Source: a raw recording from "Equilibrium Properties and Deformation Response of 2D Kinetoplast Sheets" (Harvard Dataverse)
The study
The authors purify kinetoplasts, the mitochondrial genome of the trypanosomatid Crithidia fasciculata, each a sheet of thousands of interlocked DNA rings, and film them singly in microchannels, either at equilibrium or driven by an electric field into a narrow constriction.

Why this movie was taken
It is one of ten equilibrium recordings, made to measure the undisturbed sheet's properties; nobody chose it for a particular event. The sample is cell-free: one kinetoplast in 0.5x TBE with beta-mercaptoethanol and polyvinylpyrrolidone. Grey is fluorescence of the DNA dye YOYO-1 (63x/1.4 oil objective). The PDMS channel is 2 µm deep and holds the sheet face-on; its walls are not visible. The loading voltage was off and no stimulus is recorded. Single panel, 10.2 x 17.0 µm, 0.0432 µm per pixel after 4x enlargement (raw 0.173), lightly smoothed. 600 frames, 0.08 s apart, 0 to 47.92 s, each the mean of 4 raw frames taken at 50 frames/s, so faster motion is blurred. This is the first 48 s of a 100 s recording. Contrast is fixed, with no registration or bleach correction. No printed clock or scale bar; temperature unknown.

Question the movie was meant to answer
With no applied field, do the position, orientation, outline and brightness distribution of a single kinetoplast change over time, and if so how much and how fast?

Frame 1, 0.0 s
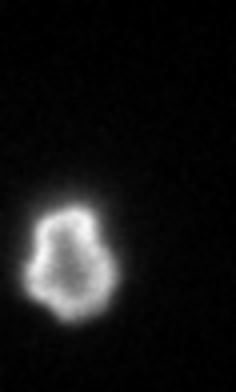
The system is a single kinetoplast, the mitochondrial genome of *Crithidia fasciculata*, stripped of its cell. From other work, it contains about 5,000 minicircles of roughly 2.5 kb, which mainly encode guide RNAs for RNA editing, and a few dozen larger maxicircles carrying rRNA and respiratory genes. All are topologically linked into one sheet, which proteins pack into a compact disc about 1 µm across in the living cell. Purified, the sheet swells: charged, flexible rings repel and fluctuate, but links prevent them from separating.

With no field applied, only thermal forces should act. The recording therefore asks how the sheet diffuses, turns and changes shape, which reflects its drag and elasticity.

Here the network lies face-on and spread open, about 5 by 4 µm. Its outline is elongated, narrower at one end, with shallow indentations, so it is not a flat round disc. YOYO-1 reports more DNA per projected area along a continuous rim than in the dimmer but still stained centre. The rim probably combines a denser border of linked rings with edges curling upward in a cup-like sheet; this view cannot separate them. The brighter narrow end may be more folded or steeply tilted. One frame cannot show whether this shape is transient or built in.

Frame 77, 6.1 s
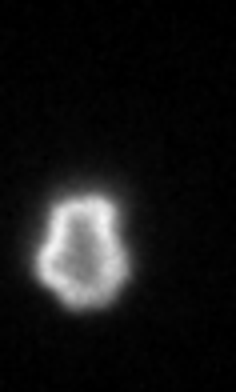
The kinetoplast wanders, rocks and flexes while keeping its basic form, as expected of a linked membrane in a thermal bath. It ends roughly 0.7 µm from its start, but the path includes a clear sideways reversal between 4.1 and 5.0 s, so Brownian motion is likelier than steady pulling. One short track cannot exclude slight residual flow or stage drift. Its long axis rocks too: it swings about 15° clockwise between 4 and 6 s, after tipping slightly the other way.

The narrow end, wide end and continuous rim all persist, so the shape noted at the start lasts at least 6 s; whether it is built in remains open. On top of it, the border fluctuates: an indentation beside the wide end deepens by only about 0.05 µm at 4.1 s, then becomes shallower. YOYO-1 signal just inside one corner of the narrow end rises by about a tenth at 1.0 and 5.0 s and falls afterwards each time. Linked rings cannot leave and return within seconds, so that edge is probably tilting or curling slightly, stacking a little more DNA along the optical axis. A broad doubled-over fold should brighten far more.

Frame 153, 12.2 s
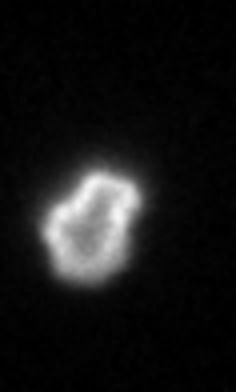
The kinetoplast now turns as well as drifts, while its border slowly reshapes. It moves about 1.2 µm overall, in uneven steps: it shifts about 0.5 µm between 7.1 and 8.1 s, goes sideways and back, then travels again after 10.2 s. Thermal jitter of the size it shows would typically carry it about 0.7 µm in this time, so chance remains possible, but a weak flow or stage drift may be adding to it. The long axis swings about 13° clockwise by 8.4 s, recovers a little, then turns nearly 20° further between 9 and 12 s, beyond the earlier rocking. Most of this is whole-sheet turning; the narrow end leans perhaps 4° beyond the wide end. The notches on both flanks deepen by less than 0.1 µm after 9 s.

YOYO-1 signal inside the narrow end is a few percent stronger from about 10 s, so the rim there is probably slightly more curled. Meanwhile the indentation low on the wide end smooths out, and that end's tip dims briefly near 10 s, perhaps as it flattens or tilts out of focus. The two-ended form survives the turn, so it belongs to the sheet rather than to its position or orientation in the channel.

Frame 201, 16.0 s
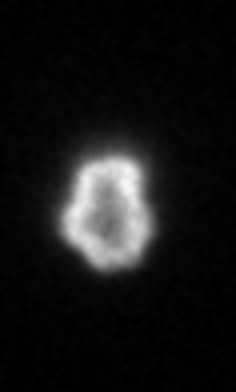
The kinetoplast swings back from its recent turn and then drifts again, so that turn was part of reversible rocking rather than steady spinning. Between 12.2 and 13.4 s the long axis returns counterclockwise by about 16–20°. Both ends swing together, with the narrow end straightening only about 5° relative to the wide end; the flank notches hardly change. Afterwards the axis eases back roughly another 10° by 16.0 s.

The sheet moves about 0.9 µm, somewhat more than half of it after 14.7 s, in the same general direction as before. By 16.0 s it lies about 2.7 µm from its start, more than twice what thermal jitter of this size would typically give. A slow residual flow or stage drift has therefore probably been adding to the Brownian motion, though the frames show no flow directly.

The YOYO-1 signal on one flank of the narrow end stays strong until about 14.7 s and then weakens slightly, while the other flank remains bright, so the two edges probably curl or tilt independently. By 16.0 s the wide end has regained a slightly brighter rim and a shallow dent. Local edges thus shift over seconds by small amounts, while the linked network keeps its two-ended form.

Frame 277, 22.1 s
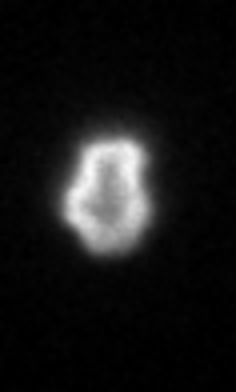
The kinetoplast keeps moving in steps and rocks once as a whole. It shifts roughly 0.4 µm by 17.0 s, stays nearly put until 20.1 s, moves a similar distance toward its narrow end by 21.0 s, then slips about 0.3 µm sideways by 22.1 s. The net shift, under 0.8 µm, is within what thermal jitter can give, so directed drift is weak or absent here. From about 18 s the long axis turns some 15° clockwise, until 21.0 s, and returns by 22.4 s. The narrow and wide ends turn together to within a degree or two, so this is rigid rocking of the sheet rather than bending at the waist, and the flank notches deepen only by hundredths of a micrometre.

The bright patch on one flank peaks near 17.0 s, fades by a few percent until 21.0 s, then partly returns. That reversal fits a rim that tilts or curls slightly and relaxes; it is not simple bleaching. A dent low on the wide end fades by 21.0 s, probably by flattening or tilting. The two-ended form still persists.

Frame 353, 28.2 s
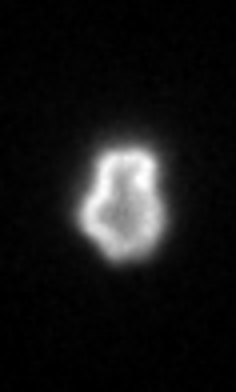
The kinetoplast opens slightly at its waist and then narrows again, so its width there fluctuates around a lasting value. The waist widens from about 3.0 to 3.15 µm by 25.1 s and is back near 3.0 µm by 28.2 s, a change of about 5% that the wide end roughly follows. Thermal flexing in the plane or a small change in tilt could produce it. The whole sheet also rocks: its long axis leans to about 24° clockwise of its starting direction near 25.5 s and swings back by nearly 20° by 27 s, with little lasting rotation. The narrow end contributes only a few degrees of its own.

By 28.2 s YOYO-1 signal gathers in a patch just inside one flank, about 15% above its usual level. That is too little for a broad doubled layer of sheet, so a slight upward curl or tilt of the rim is likelier, although a very narrow fold would be diluted by optical blur.

The sheet moves roughly 0.7 µm net, first slightly toward its wide end and then, mostly after 26 s, sideways. That change of direction fits Brownian motion. The two-ended outline persists for 28 s.

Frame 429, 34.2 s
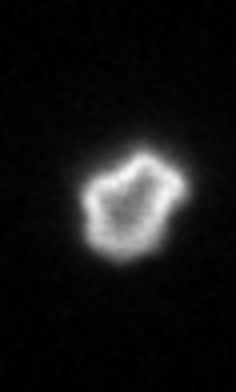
The kinetoplast now turns as a whole, its biggest rotation so far. By 34.2 s it has swung roughly 35° clockwise. The narrow end's cap, the wide end's side bulge and its lower corner all turn the same way, so this is more than a bend at the waist. The turn comes unevenly, fastest between 29.2 and 30.2 s and again between 31.2 and 32.2 s. Centre displacement stays within about 0.5 µm, so turning and drifting are not tightly coupled. Thermal torque is the likeliest cause, though one excursion cannot exclude weak flow.

The bright patch inside one flank fades within about 1.5 s, gone by 29.8 s, as expected if the rim there had only curled or tilted for a moment. YOYO-1 signal at the wide end's tip, until now the dimmest part of the rim, rises by about a tenth between 30 and 33 s and is still raised at 34.2 s. Linked rings cannot have migrated there, so the tip has probably curled up or come into better focus; the sheet's new heading in unevenly blurred optics could contribute. The waisted, two-ended outline survives the turn, arguing against a shape imposed by the surroundings.

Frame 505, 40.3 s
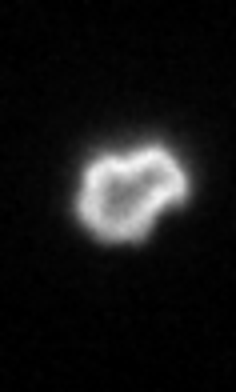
The kinetoplast keeps its new heading and turns further, roughly 25° clockwise by 38.3 s, instead of swinging back. The cap of the narrow end and the wide end turn together, mostly between 35 and 38.3 s, and the angle then nearly holds, easing back a few degrees. The earlier idea of reversible rocking therefore fits only the first swings: no preferred orientation is evident, as expected of rotational diffusion. At the pace of its turning across these frames the sheet typically turns about 18° in 6 s, some fourfold less angular diffusion than a free disc this size in water, probably because the channel walls add drag.

The sheet's centre shifts about 0.5 µm by 36.2 s, moves sideways and part of the way back by 38.3 s, then moves out again by 39.3 s, favouring Brownian motion over steady flow.

The border also changes. One flank's notch bows slightly inward near 38.3 s with two patches of strong YOYO-1 signal. The opposite notch deepens from about 0.2 to 0.3 µm by 39.3 s, as the wide-end shoulder beside it stands out, and then relaxes only partly. Slow curling of that edge is likely, although uneven blur at the new heading may exaggerate it. The waisted form endures.

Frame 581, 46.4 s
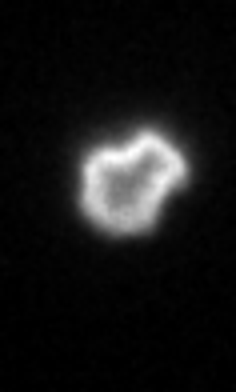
The kinetoplast rocks to and fro and reverses part of its earlier turn, as a sheet with no preferred heading would. It swings about 10° counterclockwise by 40.9 s, tips back roughly 15° clockwise by 42.3 s, then turns 20–25° counterclockwise by 45.2 s and gives back a little by 46.4 s. The narrow end's cap and the wide end's corners turn together, so most of this is whole-sheet rotation. Its centre barely moves on balance until 42.3 s, shifts about 0.4 µm by 44.4 s, then wanders sideways, which again suits Brownian motion, though weak drift cannot be excluded.

The sheet also flexes on a scale of about a second. YOYO-1 signal strengthens at one notch by 43.4 s, while the opposite flank is brightest at 45–46 s, when its own notch is deepest. At 45.4 s the wide end is about 0.1 µm slimmer than at 46.4 s, when its tip also dims slightly, probably by flattening or tilting. The other notch stays about 0.25 µm deep, so its recent deepening lasts.

The waisted form has now outlasted many such fluctuations over 46 s, so it is probably set by how the network's rings and border are linked, though a very slow mode remains possible.

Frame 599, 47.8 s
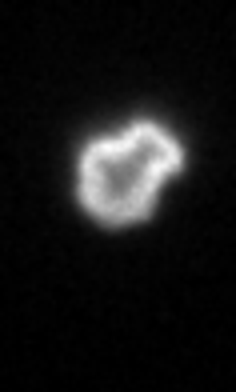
The kinetoplast takes one more short step and flexes slightly at its waist without lasting rotation. It shifts roughly 0.4 µm, mostly by 47.1 s, then stays nearly put, while its long axis rocks by less than 10° and ends close to where it began. Translation and rotation again vary independently, as expected of Brownian motion.

One flank's notch becomes about 0.1 µm shallower by 46.9 s and deepens again just after 47.1 s, and YOYO-1 signal near it stays strong and is compact at 47.8 s. The rim there probably curls and relaxes within a fraction of a second, by an amount no greater than elsewhere along the border. The wide end's tip remains dimmer and broader than the flanks, perhaps because it lies flatter or slightly out of focus.

Over 48 s, the linked network has wandered and turned by tens of degrees, while its border has fluctuated by only about 0.04 µm around a waisted outline with a dimmer centre. Small, fast bending therefore rides on a long-lived shape, although this recording cannot show whether ring linkage itself fixes it.

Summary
A kinetoplast is a sheet of thousands of linked DNA rings. The links hold it together while thermal forces move and bend it. This one starts face-on, about 5 by 4 µm, with one narrow end, one wide end and a YOYO-1-rich rim around a dimmer centre (0 s). It wanders in uneven steps, reaching about 4.6 µm from its start by 47.8 s; some 3.3 µm of that comes before 19 s, in one general direction. Its long axis turns about 33° clockwise by 12.2 s and is largely back by 28.2 s. It then turns as a whole, about 60° further by 38.3 s, and partly reverses after 42.3 s.

Meanwhile the border flexes slightly. The waist widens by about 5% and narrows again between 22 and 28 s, and a patch about 15% brighter appears inside one flank at 28.2 s and fades within 1.5 s. After 30 s the wide end's tip brightens by about a tenth, and one notch deepens from roughly 0.16 to 0.26 µm. Such changes probably reflect curling or tilting, since linked rings cannot leave; the later ones may partly be optical. The two-ended outline and dim centre persist throughout.

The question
All four properties change, by very different amounts. Position spreads at about 0.018 µm²/s over times up to 2 s, roughly a tenth of what a free disc this size would show in water; heading diffuses at about 0.008 rad²/s, about a quarter of it. Channel walls probably supply the extra drag. Heading ends roughly 50–55° clockwise of its start (47.8 s). The border fluctuates by only about 0.04 µm around its average, less than 2% of the radius, and local brightness seldom departs from its average by more than 15%. Total YOYO-1 signal stays within about 2% from start to end, so bleaching explains none of this.

Diffusion alone does not explain the whole path. Jitter of this size should carry the sheet about 1.9 µm in 48 s, and a shift of 4.6 µm has a chance of a few in a thousand. Slow residual flow or stage drift probably added to the first 19 s; afterwards the motion fits diffusion. Another kinetoplast in this dataset travelled 18 µm in 40 s with the voltage off, so such drift does occur. One track gives only approximate coefficients, and averaging hides the fastest bending.

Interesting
1. The sheet keeps unequal lobes through every turn. Three other sheets in the dataset each keep a different indented outline for 40–48 s, so the outline seems particular to each network. Linkage may be uneven, from isolation damage or perhaps from incomplete replication or division. Confidence: high for persistence, low for cause. Test: compare sheets from synchronised cells, measuring total DNA and replication labelling.

2. The sheet turns almost rigidly. The narrow end seldom leans more than about 5° relative to the wide end, and the waist flexes no more than the rest of the border, so it is not a soft hinge. Confidence: moderate, because bending out of the plane is hidden. Test: track border curvature at full frame rate, with fast three-dimensional imaging.

3. The rim stays brighter than the centre. Other work on *Crithidia* finds maxicircles enriched at the periphery, where simulations suggest they act like an elastic band that buckles the sheet (PMC12604670), and more overlapping DNA at the edge than in the middle (PMC6029474). Upward curl or uneven dye binding could also contribute. Confidence: high for the pattern, low for the cause. Test: cut the maxicircles selectively, compare stains and dye loads, and image the same sheets by atomic force microscopy.

